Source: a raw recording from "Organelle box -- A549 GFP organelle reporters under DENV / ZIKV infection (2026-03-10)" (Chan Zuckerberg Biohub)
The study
Live A549 human lung adenocarcinoma cells, each well carrying one GFP-tagged organelle marker, were imaged in 3D every 6 h on a spinning-disk confocal in two uninfected wells, a Dengue-infected well and a Zika-infected well. The collection allows each organelle to be compared across these conditions.

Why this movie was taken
It is one of 16 fields with this marker from Zika well D1; nobody chose it for what it shows, and it may be uneventful. Left: GFP-tagged NPM1, a nucleolus marker, as a maximum projection that may not span the cells' whole depth (gamma 0.7, fixed contrast, brightest parts can saturate). Right: label-free phase, one plane, reconstructed from brightfield. Scale 0.353 µm per pixel. There are only 4 frames, at 0, 6, 12 and 18 h after the first; filming began a few hours after virus was added, dose not given. No channel reports which cells are infected. Cells can move, divide or detach unseen between frames. Bleaching, drift and focus are uncorrected. Fields of one well may overlap and are not independent replicates.

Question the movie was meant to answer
In a well given Zika virus, does the NPM1 signal or the cells' number, shape or appearance in phase change over 18 h, and if so, how, and does this differ from uninfected wells?

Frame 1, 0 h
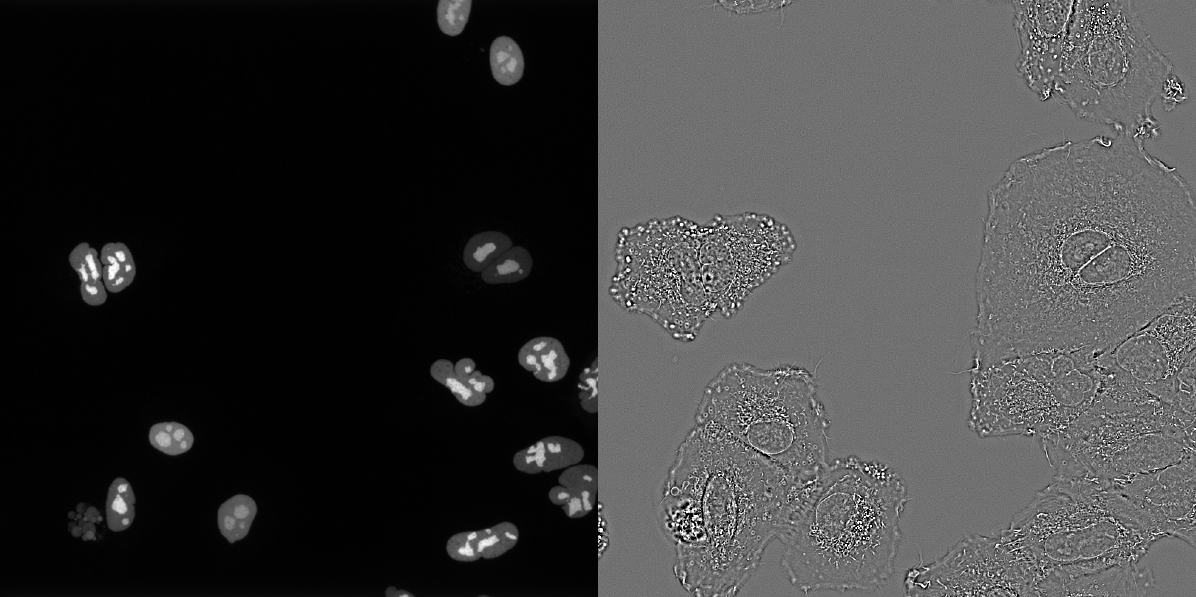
These A549 cells are making ribosomes in their nucleoli, and GFP-NPM1 reports where the outer granular component lies. There NPM1 binds ribosomal RNA and proteins, condensing into a liquid-like phase that exchanges with a dilute nucleoplasmic pool. In other work, blocking rRNA synthesis rounds nucleoli and releases NPM1 into the nucleoplasm. Zika copies its RNA on ER membranes, but flavivirus capsid can also enter nucleoli, so the movie asks whether infection disturbs this partition.

The population is already heterogeneous. Many nuclei hold irregular, NPM1-rich nucleoli against a dim nucleoplasm, consistent with active ribosome production. Several in the lower-left cluster and near the upper edge instead have rounder nucleoli with weaker contrast against the nucleoplasm, which could reflect stress, cell-cycle stage or reporter level. One very large, flat cell contains two abutting nuclei, probably after failed cytokinesis, and other nuclei are deeply lobed; such abnormalities can occur in uninfected cancer cells too.

Most cells remain spread and attached. In the lower-left cluster, dim NPM1-positive globules coincide with a compact, vesicle-filled body in phase, probably an apoptotic remnant lying on or engulfed by its neighbour. None of this identifies infected cells.

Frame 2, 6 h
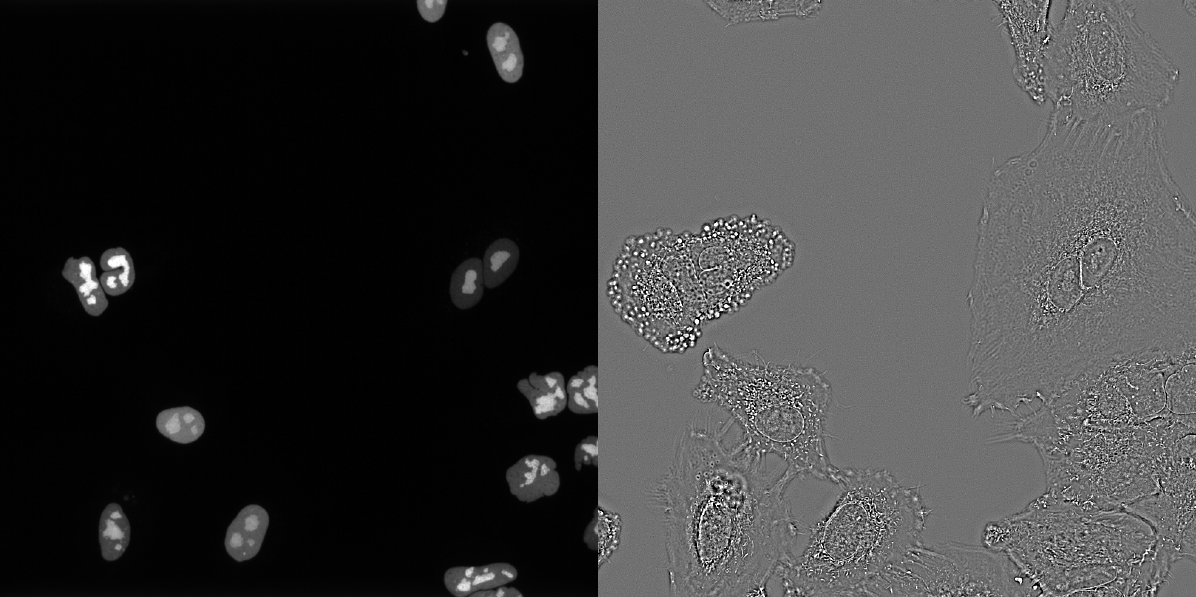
The cells keep NPM1 concentrated in their nucleoli while they crawl and reshape, so this interval gives no sign of general nucleolar breakdown. The large binucleate cell rotates its two nuclei, and each still holds one compact main nucleolus against a dim nucleoplasm. In the isolated island, nucleolar pieces become more continuous, one curving into a C, perhaps by liquid-like fusion, though nuclear turning could change their overlap in projection. Lower-contrast nuclei stay low in contrast, which favours lasting cell-to-cell differences over a new response.

In the crowded group, the deeply lobed nucleus probably moved toward its neighbours as its cell withdrew beneath the large cell, but 6 h gaps leave identities uncertain. Lower-left cells pull partly apart, staying linked by thin extensions, and two of their nuclei widen by 20–30% in projection, through flattening or interphase growth. The NPM1 globules there fall below a tenth of their signal, yet a vesicle cluster remains in phase at the tip of the same nucleus. The remnant may be losing its protein to digestion, or its globules may have risen out of the imaged depth; this interval cannot separate them. The island's margin carries more rounded, refractile bodies, possibly blebs from stress or retraction. No division or new death is evident, and these changes aren't Zika-specific.

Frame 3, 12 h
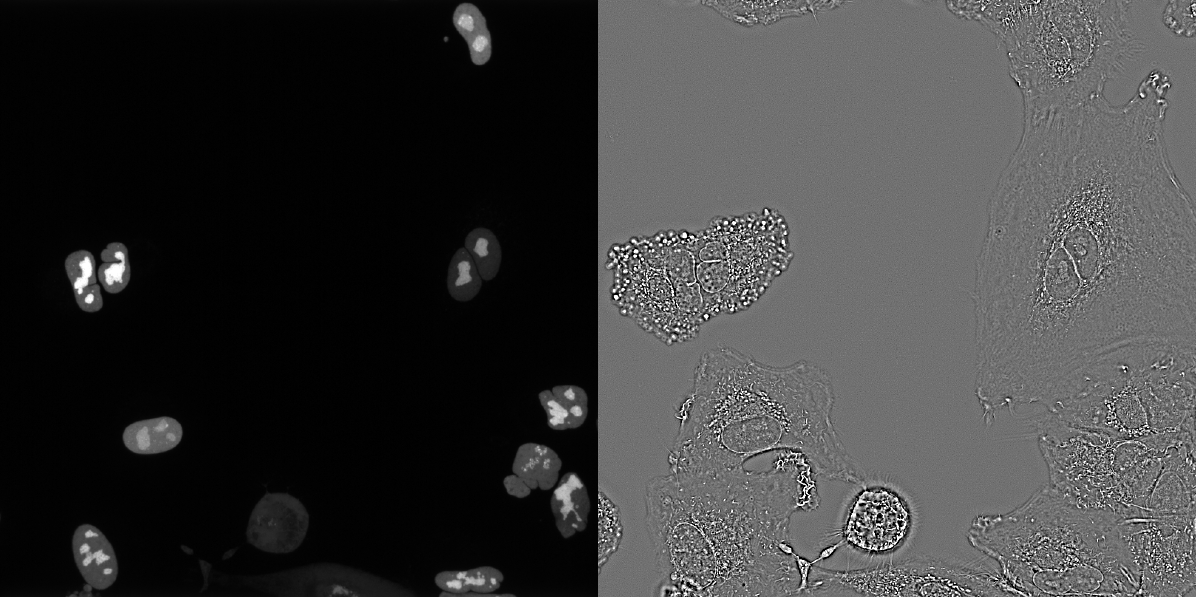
Two neighbouring cells at the lower edge have let NPM1 spread beyond the nucleus, probably by different routes. One, probably the lower-left cluster's right-hand member, has rounded up on radiating retraction fibres; its nuclear outline is gone, and dim NPM1 fills its body and, apparently, a retracted tail. Mitosis does this: nucleoli disassemble and the envelope opens, diluting NPM1 through the cell. An NPM1-poor zone about 13 by 7 µm could be chromosomes, but it is much broader than the thin metaphase plates of uninfected cells here, and faint nucleolar specks persist, so division may be early or disordered; the coarse phase texture leaves vacuoles or death open. The other cell stays flat and keeps a nuclear outline and nucleolar pieces while NPM1 fills its cytoplasm, which fits an envelope rupture, or recent mitotic exit, better than ongoing division. Uninfected fields show cells of each kind, so neither points to Zika.

Elsewhere NPM1 mostly stays partitioned. The island's right-hand nucleus is cleft from one side beside a larger nucleolar mass, and its refractile margin persists without collapse. In the crowded group, a nucleus that has hardly moved disperses its nucleoli into small dim specks: their area falls from about 44 to 30 µm² and their NPM1 from 3 to 2.2 times the nucleoplasm, beside a separate-looking lobe. That fits nucleolar stress in one cell. Dim NPM1 globules lie against the lower-left nucleus.

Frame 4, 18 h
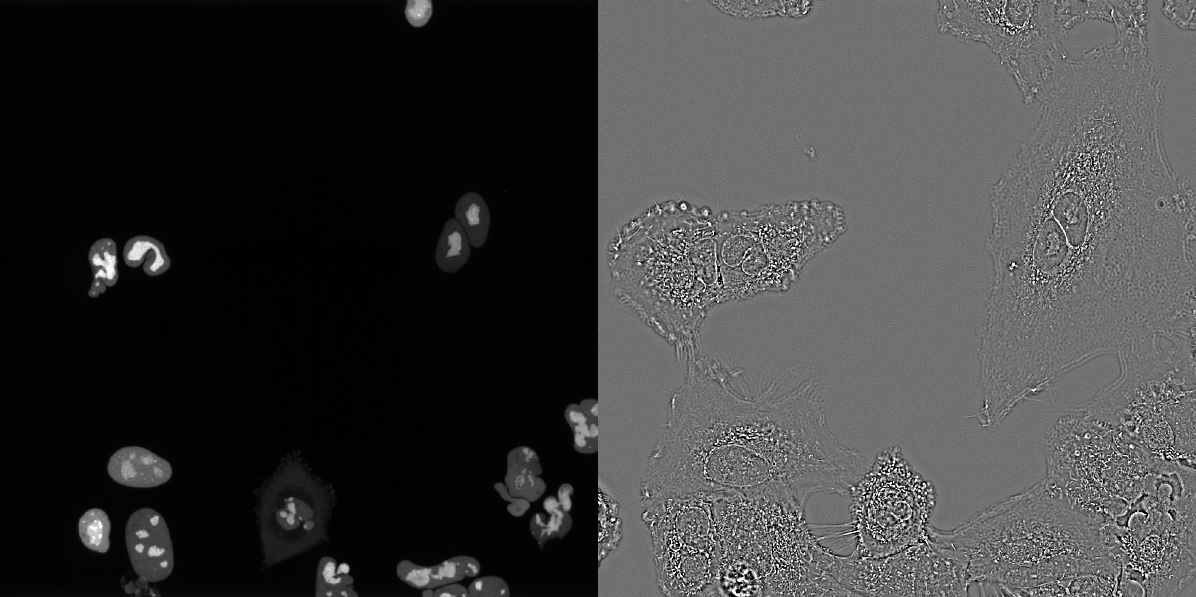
The rounded cell at the lower edge appears to have rebuilt a nucleus. At its place a spread, attached cell now holds compact NPM1-rich nucleoli inside a nucleus split into lobes and a small satellite, while dim NPM1 still fills the cytoplasm out to its bleb-studded edge. If it is the same cell, the death reading at 12 h is weakened. It more probably left mitosis without dividing cleanly, re-forming envelope around scattered chromosomes before all NPM1 was re-imported; no paired daughter is evident. Where the flat NPM1-leaking cell lay, a lobed nucleus now holds bright nucleoli and the cytoplasm beside it has fallen to background. If that is the same cell, it has resealed its envelope and re-imported NPM1 within 6 h, as a micronucleated cell does in an uninfected field.

The island cells have lost much of their refractile margin and extended thin processes to the cell below, so that state was reversible. The right-hand nucleus, already cleft at 12 h, opens into a horseshoe whose continuous nucleolus follows the curve. In the crowded group, the nucleus with dispersed nucleoli has not recovered: its specks are dimmer still, about 1.9 times the nucleoplasm, and it trails narrow lobes. The remnant with NPM1 globules still lies against the lower-left nucleus, and a further NPM1-rich nucleus has joined that cluster, probably from outside the field. Most nuclei retain NPM1 in nucleoli, so no population-wide nucleolar collapse occurs by 18 h.

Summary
These cells concentrate NPM1 in the nucleolar granular component, where ribosomal subunits assemble, in exchange with a dilute nucleoplasmic pool. Nuclear shape, import and cell-cycle state all affect this partition. At 0 h most nucleoli are NPM1-rich, but a low-contrast class exists and several nuclei are already lobed. At 6 h cells crawl, the large binucleate cell turns its nuclei, and the island's edge fills with refractile bodies. At 12 h two lower cells carry NPM1 throughout the cytoplasm: one rounded on retraction fibres, probably in mitosis, the other flat with a nuclear outline still present. By 18 h a spread cell in the rounded cell's place has nucleoli in a fragmented nucleus with NPM1 still in the cytoplasm, while the flat cell's site holds a lobed nucleus in NPM1-free cytoplasm. From 6 to 18 h one crowded nucleus disperses its nucleoli into dim specks. The island then loses much of its refractile margin as one cleft nucleus opens into a horseshoe. A dead-cell remnant with NPM1 globules, nearly invisible in NPM1 at 6 h, lies against the lower-left nucleus again at 12 and 18 h, so it probably persisted.

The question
The movie answers partly. NPM1 changes strongly only in individual cells: two spread it into the cytoplasm at 12 h, one still does at 18 h, and one disperses its nucleoli. Most nuclei keep NPM1 in nucleoli in all four frames. Cells move, spread and reshape without obvious mass loss; counts are unreliable because cells cross the edges, and no completed division is caught. Compared with four uninfected fields, most of this is ordinary: those also hold stable low-contrast nuclei (none to just over half of measured nuclei per frame, against about 30–45% here), lobed nuclei, rounded mitotic cells, cells with leftover cytoplasmic NPM1 after division, and a micronucleated cell that leaks NPM1 in one frame and regains it. Clearly lobed nuclei rise from two to five here at 18 h, against none to three per control frame, too few to call. Only the dispersed nucleoli lacked a match: in controls comparable specks appeared in cells just leaving mitosis, with NPM1 in their cytoplasm. One cell without an infection marker cannot be assigned to Zika.

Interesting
1. The rounded cell of 12 h probably rebuilt a lobed nucleus by 18 h, and its flat neighbour probably resealed a leaking one. I am moderately confident of abnormal mitosis in the first, less of either identity. Imaging every 5–10 min with histone and nuclear-import reporters, plus viral antigen staining, would separate mitotic slippage, failed segregation and envelope rupture.

2. One crowded nucleus loses about half its nucleolar area between 6 and 18 h, and nucleolar NPM1 falls from 3 to 1.9 times the nucleoplasm. In Zika-infected neural progenitors nucleolar NPM1 drops by about 40% relative to the nucleoplasm and its territory shrinks [PMC5709411], but a damaged or otherwise stressed nucleus could do the same. Viral antigen staining and rRNA-synthesis labelling would test this.

3. An island nucleus, cleft by 12 h, opens into a horseshoe by 18 h, and its nucleolus follows. In Zika infection, cytoskeleton and ER gather around the nucleus [PMC10766649], which might indent it, but crowding or tension could too. Staining for double-stranded RNA, ER and lamin would show what fills the concavity.

4. Two lower-left nuclei enlarge in projection between 0 and 18 h, one by about 70% and one to more than double, as their cells spread. This could be cell-cycle growth or flattening, if tracking holds. Nuclear volumes from the 3D stacks and a FUCCI reporter would distinguish them.

